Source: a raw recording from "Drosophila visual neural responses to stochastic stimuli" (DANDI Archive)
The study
The authors alter ion channel expression in single cell types of the fly motion-detection circuit and ask how the timing of excitatory and inhibitory inputs sets speed tuning. T4 (light edges) and T5 (dark edges) are direction-selective; the amacrine cell CT1 inhibits T4.

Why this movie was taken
It is one of many recordings of T4/T5 responses across genotypes. By its label it is a genetic control, CT1 driver without manipulation. A living female's optic lobe is imaged by two-photon (930 nm) with GCaMP6f in T4/T5, brighter as calcium rises. Left: fluorescence, fixed contrast. Right: dF/F against each pixel's 25th percentile in the clip, -99.7% (black) to +496.1% (white). The session used visual stimuli including sine-wave gratings; what was shown in this clip, and when, is not stored. The clip covers 0-59.69 s (195 frames, 4 raw frames averaged, about 0.31 s each; 13 Hz assumed), the start of a much longer recording. Frames were already motion-corrected; 137 raw frames were moved back, so black margins, jumps and edge artefacts may occur. Horizontal stripes or uniform flicker are probably stray stimulus light. Bleaching uncorrected; scale not recorded; picture may be rotated or mirrored. Nobody chose the clip for its content.

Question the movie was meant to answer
Where and when does calcium change in T4/T5 neurons of this control fly during the visual-stimulus session?

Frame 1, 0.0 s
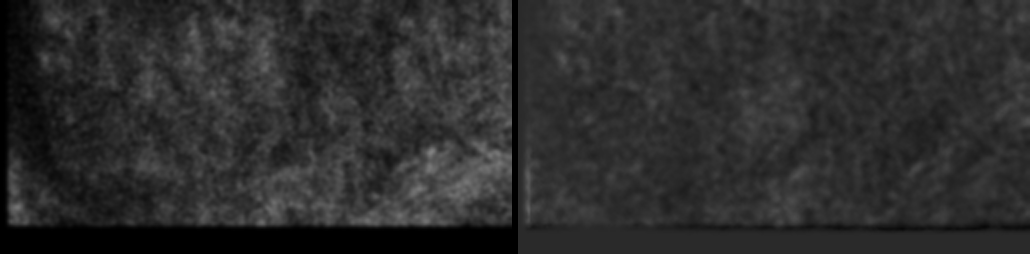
T4 and T5 neurons are the first direction-selective cells of the fly's motion pathway, and here their GCaMP6f signal reports calcium rather than voltage. From other work, T4 dendrites in the medulla compare light-edge inputs from neighbouring columns, while T5 dendrites do the same for dark edges in the lobula. Excitation and inhibition arrive at offset places and times, so motion in the preferred direction depolarises the cell and opens calcium channels, whereas the opposite direction is suppressed. Four subtypes, each tuned to one cardinal direction, send axons to separate lobula plate layers. CT1 supplies inhibition to T4, and its timing may help set the preferred speed; in this control CT1 should be intact, giving the normal response for comparison.

At the start the population is close to rest. The neurites form a dim, fine-grained mesh with darker gaps and one denser, brighter band near the edge of the tissue, which probably reflects more labelled processes or higher resting calcium; the layer cannot be identified from this frame. In dF/F that band barely stands out, and most of the neuropil lies near or slightly above its low-percentile baseline. No strongly active terminals or layer-wide response are visible, and whether a stimulus is on is unknown.

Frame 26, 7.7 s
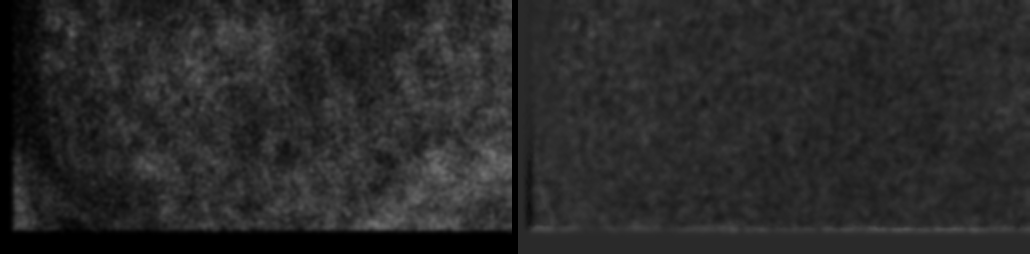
Most T4/T5 neurites stay near resting calcium through these eight seconds, with no layer-wide rise, so either no effective motion stimulus reached these cells or any response was too weak or brief to show here. The dense band keeps its raw brightness without standing out in dF/F, which supports reading it as more labelled membrane or steadily higher resting calcium rather than evoked activity.

Two small exceptions come early. A short, streak-like process near the tissue margin far from the band rises from 0.3 s, about doubles its signal by 0.6 s and stays raised until 1.5 s. A tiny pair of spots in the dimmer mid-neuropil brightens at 1.2-1.5 s. Both have faded by about 2.2 s. A few neurites probably took in calcium through voltage-gated channels and then cleared it. Two other control flies of this dataset also show a brief burst as their clips open, so the end of an earlier stimulus is possible, although a small shift of tissue into the focal plane could look similar. Fainter streaks at 3.7 and 6.5 s barely exceed the noise, and the bright line at the tissue border is a motion-correction edge, not calcium.

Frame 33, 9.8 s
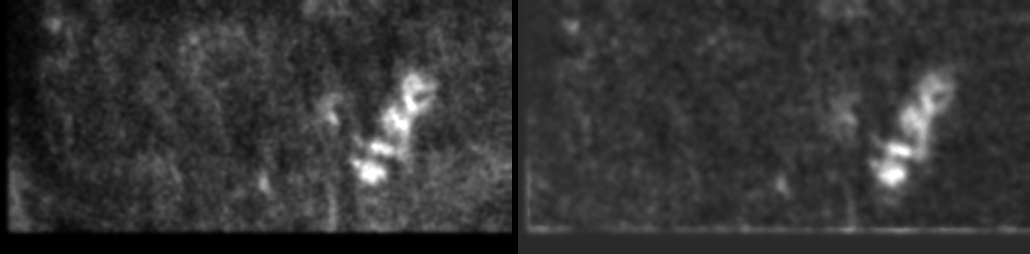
A small group of T4/T5 neurites, in the dimmer neuropil beside the dense band, now takes in a large amount of calcium, and the order in which neighbours join suggests that something is moving through their receptive fields. Nothing stands out there at 8.6 s. At 8.9 s two short, parallel processes and a patch next to them have lit up, with a fainter spot farther off. By 9.2 s a second side spot has appeared, and by 9.8 s the pair has risen about 440% above baseline, near the top of the dF/F range.

The far end of the chain strengthens last, while the farther side spot peaks at 9.5 s and is already declining. Strong excitation has probably depolarised a few cells in turn and opened their calcium channels. An edge crossing neighbouring receptive fields could give this order, since these neuropils are retinotopic, but cells of different tuning could too. Other flies of this dataset also begin to respond at about this clip time, which favours a visual cause over spontaneous activity. The patches may be boutons or dendritic branches.

A faint patch at the upper tissue edge and thin fibres also emerge, so a small focus shift may contribute, though it would not easily explain the opposite time courses.

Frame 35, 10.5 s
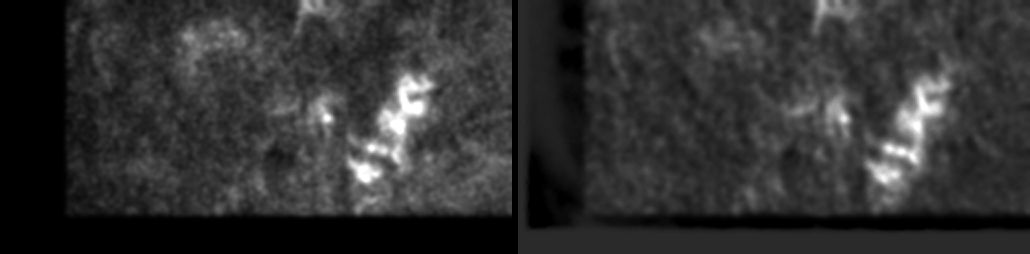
The same few T4/T5 neurites hold high calcium, and the strongest signal moves up the chain. The parallel pair nearest the lower tissue border peaked at 9.8 s and is now slightly lower, while the far end climbs from about 340% to about 430% above baseline by 10.2 s. The nearer side spot strengthens as well and the farther one fades. Neighbouring neurites excited in turn, as a moving pattern crosses a retinotopic map, would give this order; sustained firing of a few cells with different tuning is the alternative.

The view jumps by about a tenth of its width at 10.2 s, so brightness is a less certain guide to activity. The fly may have moved its brain, or the earlier frame alignment may have failed. The chain keeps its form across the jump and its patches sharpen into a zigzag of connected swellings, which argues against a wholly new plane. A patch at the upper tissue edge, already faint at 9.5 s, becomes strong and shows a thin stalk, and a faint fibre joins the nearer side spot; new excitation or a small focus change could explain either. The rest of the neuropil shows no layer-wide response.

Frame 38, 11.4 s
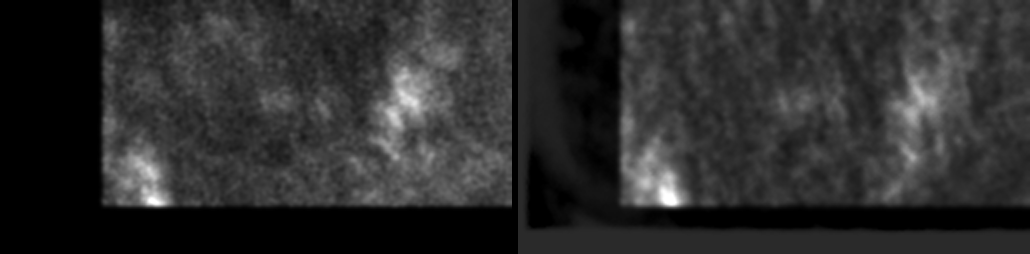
Calcium signal leaves the first group of T4/T5 neurites in the order in which they lit up, while a second, distant group becomes active. In the chain, the pair nearest the lower tissue border falls to about half its peak by 10.8 s, whereas the far end is still above half at 11.4 s. That lag repeats the lag of the onset, as expected if excitation passed along neighbouring cells and each then cleared its calcium. The chain also blurs, so some defocus may add to the loss. The side spot falls close to background by 11.4 s, and the stalked patch loses more than half its signal within one frame, at 10.8 s.

On the opposite side of the neuropil, next to the lower border and far from the dense band, a patch is faint at 11.1 s and close to the top of the dF/F range at 11.4 s. This tissue was already in view and dim, and the chain stays in register although the view shifts again, so sideways movement does not explain it. These neurites were most likely newly excited, with axial movement as the weaker alternative. Activity remains local at every moment and is not shared by the whole population.

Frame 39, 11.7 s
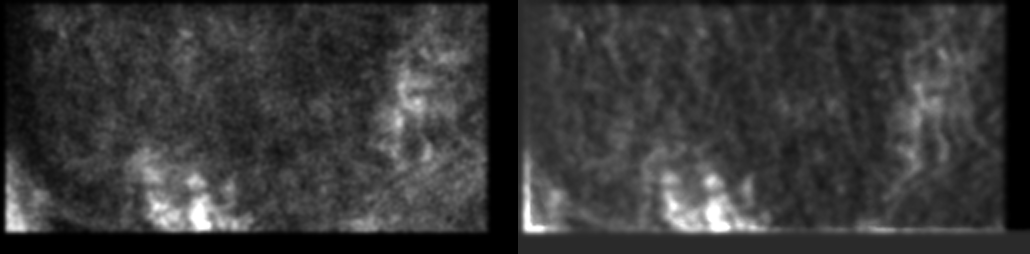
The second group of T4/T5 activity grows and moves: within one frame the brightest neurites lie closer to the dense band than the hot spot of 11.4 s, by almost a tenth of the field. Several rounded swellings joined by thin processes now shine along the lower tissue border, consistent with boutons or branches of a few cells. The first chain keeps its place, so the displacement of the bright group is not a misalignment of the whole picture. Newly excited neighbours on the side toward the band explain the spread best, as when an edge moves on to the next columns of a retinotopic map; a change of focus could still have added some processes.

The first chain resolves into fine branching neurites while its signal keeps falling, so focus and calcium are both changing there. The corner tissue across the dark margin is now bright, with a thin curved fibre beside it. It was out of view before, so its onset is unknown, and it may belong to a separate group of labelled processes. Most neuropil remains near rest.

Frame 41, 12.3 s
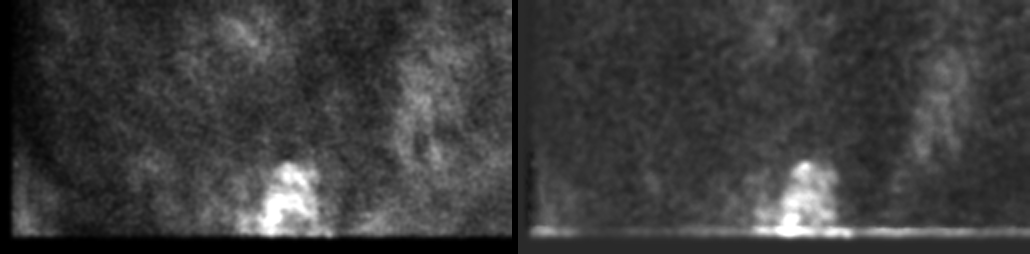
A clump of strong calcium signal is travelling through the T4/T5 neurites along the lower tissue border, toward the dense band, as different cells are excited one after another. The brightest place moves steadily from 11.7 to 12.0 and 12.3 s, by about 15% of the field width in 0.6 s, and the patches left behind drop toward background within about 0.6 s. The clump is streaky at 12.0 s and a compact dome at 12.3 s because different branches are involved each time.

This is what a moving edge should do in a retinotopic tissue: each column's T4 or T5 cells depolarise as the edge passes, take in calcium and recover, so the response is local but moves. The first chain keeps roughly its place while losing its fine branches, so a sideways shift of the tissue cannot explain the travel. Repeated changes of depth could light new branches, but would hardly produce equal steps in one direction. The blur in these frames shows that some movement remains. The corner tissue dims again by 12.3 s. A faint, diffuse streak across the neuropil is too weak to call a response, and most neurites remain near rest.

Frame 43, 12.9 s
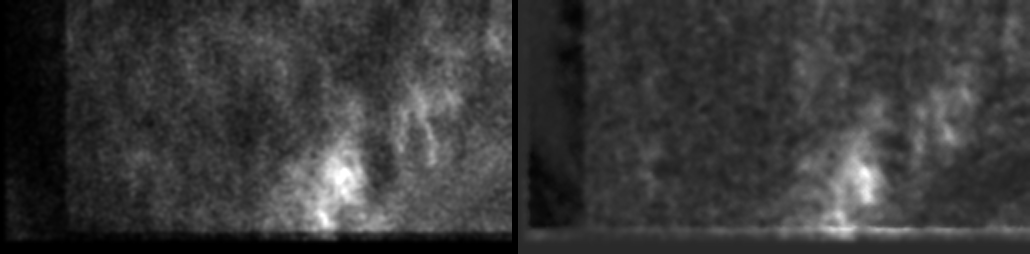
The travelling calcium response keeps its course and comes close to the first chain. Its brightest place advances by a further seventh of the field width between 12.3 and 12.9 s, at much the same speed as before. At 12.6 s the dome opens into looping, knobbly processes around dark gaps, still several-fold above baseline; by 12.9 s the core lies farther from the lower border, with a diffuse haze behind it. The front is therefore probably following a curved sheet of terminals or dendrites, with the haze left by cells that are recovering or lie out of focus.

Meanwhile the first chain resolves into two thin prongs, and a faint fibre above the clump appears at 12.6 s and has faded at 12.9 s, so small focus changes are mixed in, and the view shifts sideways once more at 12.9 s. They do not account for the regular advance. The active cells cannot be counted. The remaining neuropil shows no simultaneous, layer-wide response, as expected if only the columns under a moving edge are driven at one time.

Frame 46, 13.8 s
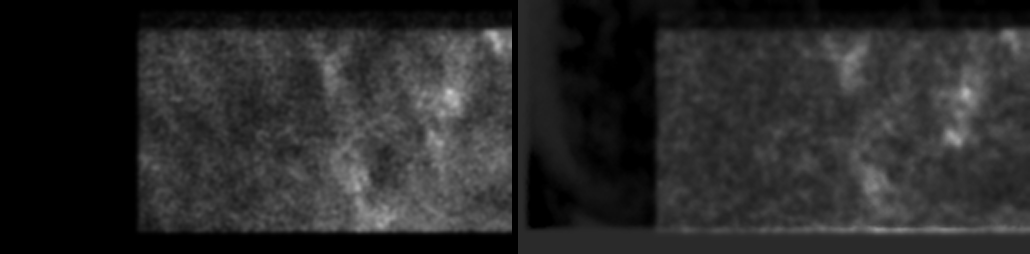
The travelling response ends beside the dense band, and the T4/T5 neurites it passed settle toward baseline. Its front reaches the edge of the rounded dark gap next to the first chain by 13.2 s and gets no farther, having crossed from the far side in about two seconds, at roughly a quarter to a third of the field width per second. Three other control flies of this dataset show a sweep along a similar arc at nearly the same clip time, so a moving visual pattern almost certainly drove it, although no stimulus record is stored.

The clump then dims over about 0.9 s, probably by calcium clearance once excitation had passed. The view jumps again at 13.2-13.5 s and the frame at 13.2 s is blurred, so lost focus may steepen the fall. At 13.5 s thin, nearly parallel fibres with bright swellings appear where the first chain lay, perhaps neurites bearing boutons, and blur into two patches by 13.8 s. A forked patch also emerges near the upper tissue edge and persists. The dark gap may be trachea, glia or an unlabelled process.

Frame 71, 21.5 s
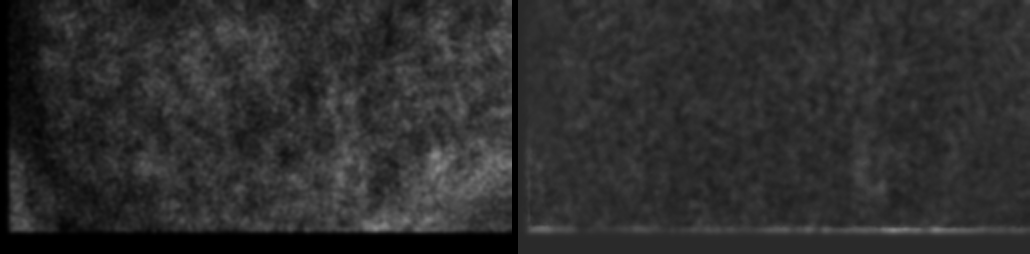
The T4/T5 population settles back near resting calcium over several seconds. The first chain is nearly gone by 15.1 s. A compact swelling beside the dark gap is bright then and faint by 16.3 s, probably as calcium is cleared. The view stays displaced until it snaps back at about 18.5 s, but once realigned the resting texture in the steadier frames resembles that before and after, so most of the decline belongs to the cells rather than to a lost plane.

Meanwhile the dense band resolves into thin, parallel oblique fibres, clearest at 14.5-16.3 s, then blurs again. This suggests a bundle of labelled processes, probably axons, brought slightly into focus, and supports the earlier reading of dense labelling rather than evoked activity.

From 18.5 s dF/F is almost flat. At 20.0-20.3 s a thin branched process far from the band, a small spot at the upper edge and the strand beside the gap brighten together; by 21.5 s only the strand stays faintly raised. Slight axial movement would explain such scattered coincidence, though brief shared excitation remains possible. No layer-wide response appears.

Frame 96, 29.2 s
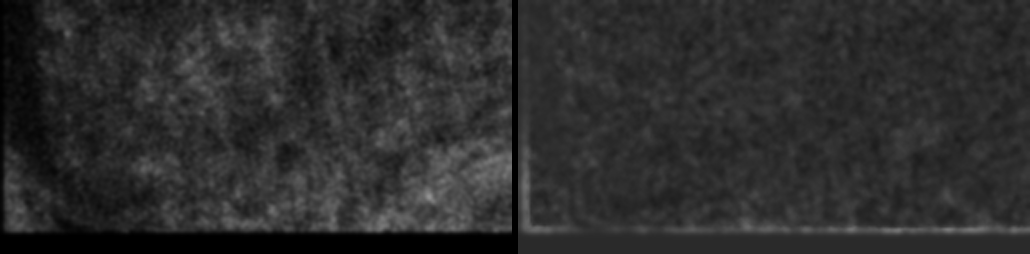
A second wave of calcium travels through the T4/T5 neurites toward the dense band, so neighbouring cells are again excited in turn. It begins at 23.7 s near the tissue margin far from the band, reaches the lower border by 24.0 s, passes mid-field at about 24.5 s and arrives beside the band by 25.2-25.5 s as a broad, hazy swath. It follows the same outer track as the wave of 11.4-13.2 s, about 12.3 s later, at similar speed but with roughly half the dF/F. The tissue margin stays in place and the resting texture is unchanged, so a new depth does not explain it. Three other control flies show the same wave within half a second, which points to a moving edge or bar as the common cause.

Before it, at 21.8-22.2 s, a hooked, beaded process beside the dark gap brightens about threefold over baseline. This starts before the view jumps at 22.5 s, so movement did not create it; by 22.8 s a looping branch joins it, and both fade by 23.7 s. Afterwards faint remnants persist, a patch near the upper tissue edge returns at 27.4-28.0 s, and by 29.2 s the population is at rest.

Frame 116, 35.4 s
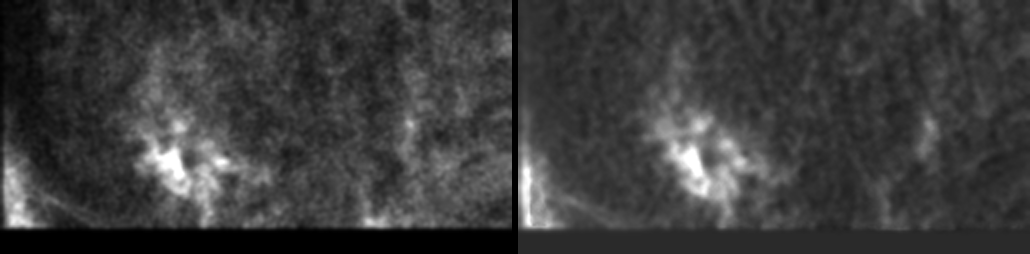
After about four quiet seconds a third wave of calcium crosses the T4/T5 neurites, and this one runs the opposite way, from beside the dense band toward the far tissue margin. Until 32.6 s the population stays near rest, with faint isolated spots, and then oblique fibres sharpen in the dense band. At 33.8 s a string of patches lights up from the upper edge down beside the band. The bright core then moves through mid-field at about 34.8 s and by 35.4 s is a knobbly, branched clump well away from the band, near the top of the dF/F range. A beaded process reaching the lower border fades behind it.

Other control flies show a wave in this direction at almost the same clip time, so a moving pattern that has reversed direction is the likely cause. The wave runs mostly along an inner line of the arc, whereas the two earlier waves followed its outer edge. In other work, T4/T5 terminals tuned to opposite directions occupy separate lobula plate layers [PMC7069908], so this may be a second layer. The resting texture holds steady apart from the band's fibres, which leaves little room for a depth change. The corner tissue and its thin fibre light up at 35.4 s, as they did at 11.7 s.

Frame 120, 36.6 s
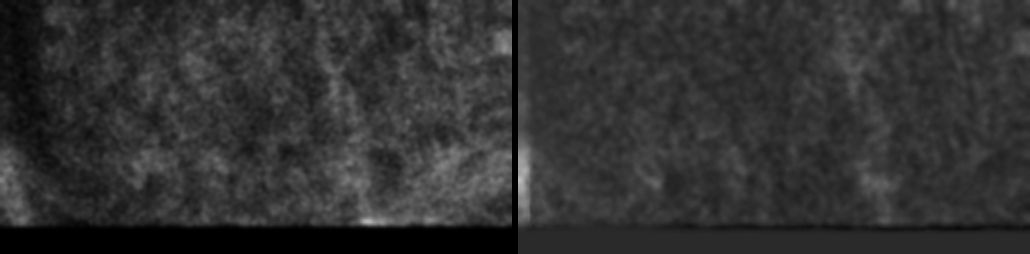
The third wave of calcium runs out near the tissue margin farthest from the dense band, and the T4/T5 population returns to rest. At 35.7 s the brightest neurites are a knobbly, oblique group farther out than the clump of 35.4 s; by 36.0 s only a weak mesh with small spots remains there, and by 36.3 s dF/F is close to baseline. Any one place along the path is strongly raised for only about 0.6-0.9 s. Excitation has therefore moved on and the cells clear their calcium quickly, as expected when an edge leaves their receptive fields.

The corner tissue and its thin fibre peak at 35.7 s and fall by 36.3 s, a little later than the nearby neurites. They were also bright during the first wave but not during the second, so they may be processes that respond to only some of the stimuli, for example to one edge polarity. The resting texture of the neuropil barely changes through these frames, which argues against a shared loss of focus, although slight axial movement may sharpen the band's outline. A faint elongated strand across the mid-neuropil persists at 36.6 s, without any layer-wide response.

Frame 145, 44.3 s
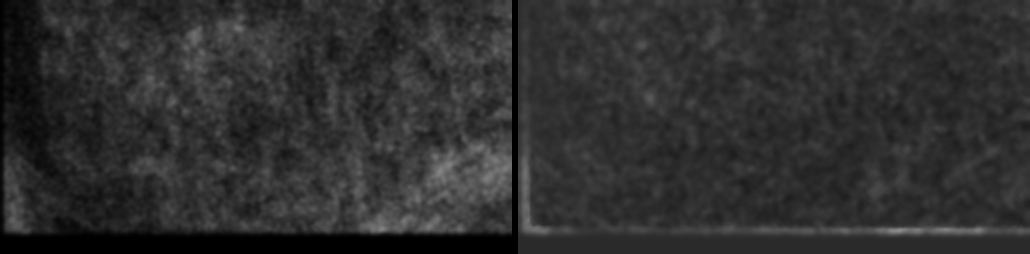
The T4/T5 population is mostly quiet, but three small groups of neurites produce brief, local calcium signals in nearly still tissue. At 38.2-38.8 s a short forked process beside the dense band, where the first chain lay, rises about threefold over its baseline and fades. At 41.2-42.2 s a ring-like patch beside the dark gap brightens more weakly. The strongest signal comes near the upper tissue edge, far from the band: a faint patch at 41.8 s becomes a compact hot spot with short prongs at 42.5-42.8 s, about 450% above baseline, then falls by half by 43.4 s and is nearly gone at 44.3 s. A weaker bent process beside it follows a similar course.

Strong excitation probably opened calcium channels in one or a few cells each time, and the events stay in place rather than travelling. The tissue margin and dense band keep their positions and the resting texture changes little, so displacement does not explain them, though small depth shifts may contribute. Other flies of this dataset show no comparable burst at 42-43 s, so this event may be spontaneous or particular to this fly's plane. No layer-wide response appears.

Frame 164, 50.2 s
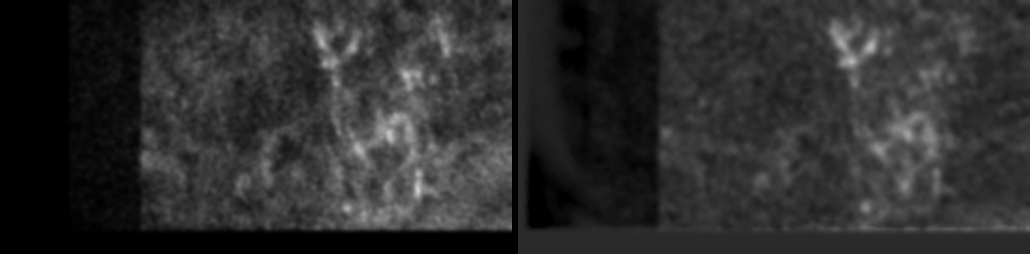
A fourth wave of calcium travels through the T4/T5 neurites, again away from the dense band. After a quiet start a bent process appears beside the band at 46.2 s. From there the bright group moves steadily outward: a hooked cluster at 46.5-46.8 s, a branched knot at 47.1 s, a C-shaped, knobbly arc at 47.4-47.7 s, and looping neurites by the far tissue margin at 48.0-48.3 s, several-fold above baseline throughout. It follows much of the path of the wave of 33.8-36.0 s, about 12 s later and at similar speed, and other control flies show it at the same clip time. Neighbouring cells are thus excited in retinotopic order, probably by an edge moving in that direction.

The view jumps at 45.8-46.5 s but is nearly back by 46.8 s, and the dense band keeps its outline, so changing depth is not needed to explain the travel. The corner tissue stays dim this time. Once the wave has passed, other neurites beside the band respond: a forked process appears at 49.2 s and, by 50.2 s, is joined by a thin stalk to a beaded ring of branches, perhaps parts of one or a few cells. The darkened side is tissue out of view, not a calcium fall.

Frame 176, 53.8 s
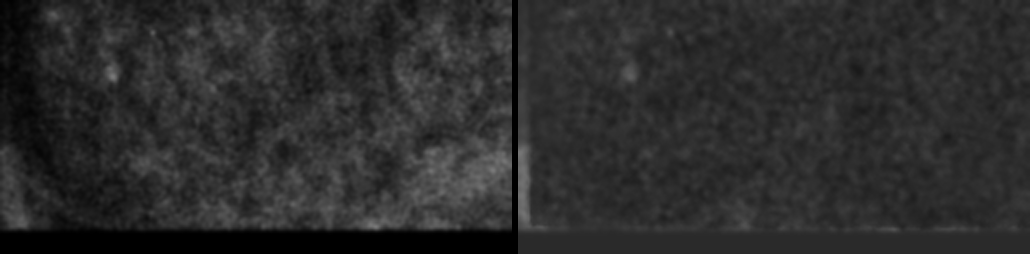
Calcium signal in the active T4/T5 neurites falls back to rest over about three seconds. By 50.8 s the fork has dimmed and the beaded ring has blurred, while patches nearer the dense band brighten. The view is still shifting back, but the realigned resting texture hardly changes, so the handover may be real excitation of cells closer to the band; a small change of depth could add to it.

From 51.4 s the tissue margin and dense band hold their places and the remaining patches keep declining. The strongly raised area shrinks by more than half between 50.2 and 51.4 s and by a further six-fold by 52.6 s. The patch nearer the upper tissue edge drops by 52.0 s, whereas a hazy patch close to where the ring lay weakens more slowly and is almost gone at 53.2 s. Such a gradual decay in steady tissue suggests calcium clearance after excitation has ended, and cells recovering at different times.

By 53.8 s the population is near rest, except for a small spot near the tissue margin far from the band, perhaps the process that was active in the first two seconds, since it lies in the same place. No layer-wide response appears.

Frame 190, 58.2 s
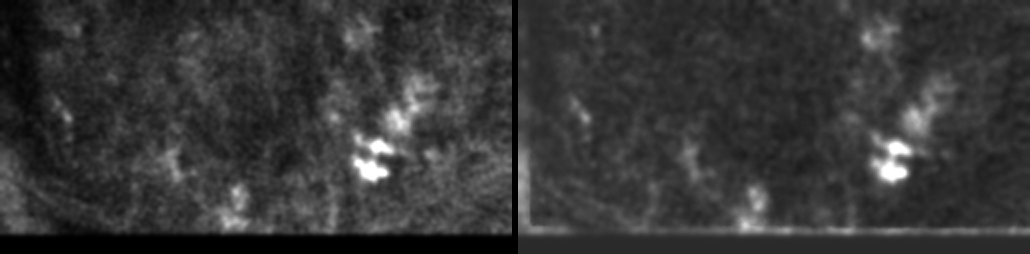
A few T4/T5 neurites beside the dense band take in calcium strongly after about three quiet seconds, and they are the same ones that began the first episode. The lone spot of 53.8 s is nearly gone by 54.5 s, and until 56.9 s only a faint curved strand shows in the mid-neuropil. At 57.2 s the thin fibre along the tissue margin brightens; at 57.5 s two short, nearly parallel processes light up, and by 57.8 s, in almost the same form and place, they are near the top of the dF/F range. Continued calcium entry explains this growth better than a new plane would.

This pair first lit up at 8.9 s, 48.6 s earlier, and in both episodes a knobbly chain then extends from it toward the upper tissue edge, here by 58.2 s. Such a close repeat, in place and in order, suggests that the same visual pattern has come round again and drives the same cells. Weaker patches also appear by 58.2 s near the upper edge, in mid-neuropil and at the lower border. The dense band and tissue margin keep their outlines, so axial movement is probably small. Activity is still patchy rather than layer-wide.

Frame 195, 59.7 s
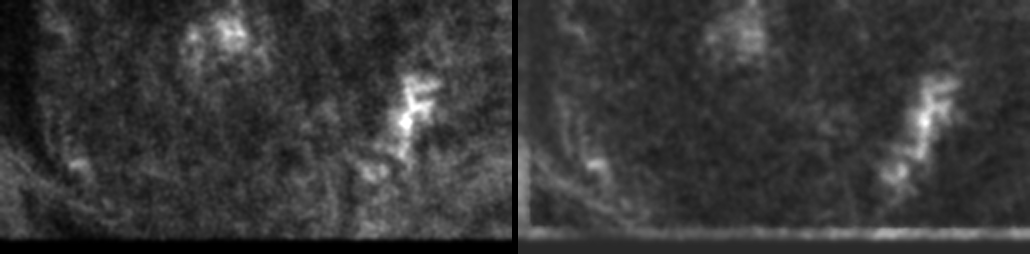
The T4/T5 neurites beside the dense band repeat the sequence of the first episode: strong calcium in the parallel pair, then along the chain toward the upper edge. The pair stays near the top of the dF/F range until 59.1 s and falls to about half by 59.7 s, while the chain, which rose later, stays high and sharpens into a continuous, forked process. The first episode showed the same lag between the lower and upper ends, and the whole pattern closely resembles that of 9.8 s, so neighbouring cells or branches are probably excited in turn by a recurring stimulus rather than revealed by a chance change of depth.

A group near the upper tissue edge, not evident at 58.2 s, brightens in place to about threefold above baseline by 59.4 s while the pair is still high, which fits new excitation; a hazy patch was raised in much the same place at 10.2-10.5 s. The lower-border patch fades by 58.8 s. Some frames, especially 59.4 s, are slightly displaced or blurred, so small movements add to the changes. Thin fibres emerge at the tissue margin and corner at 59.7 s. The clip ends with activity still local, and the stimulus itself is not recorded.

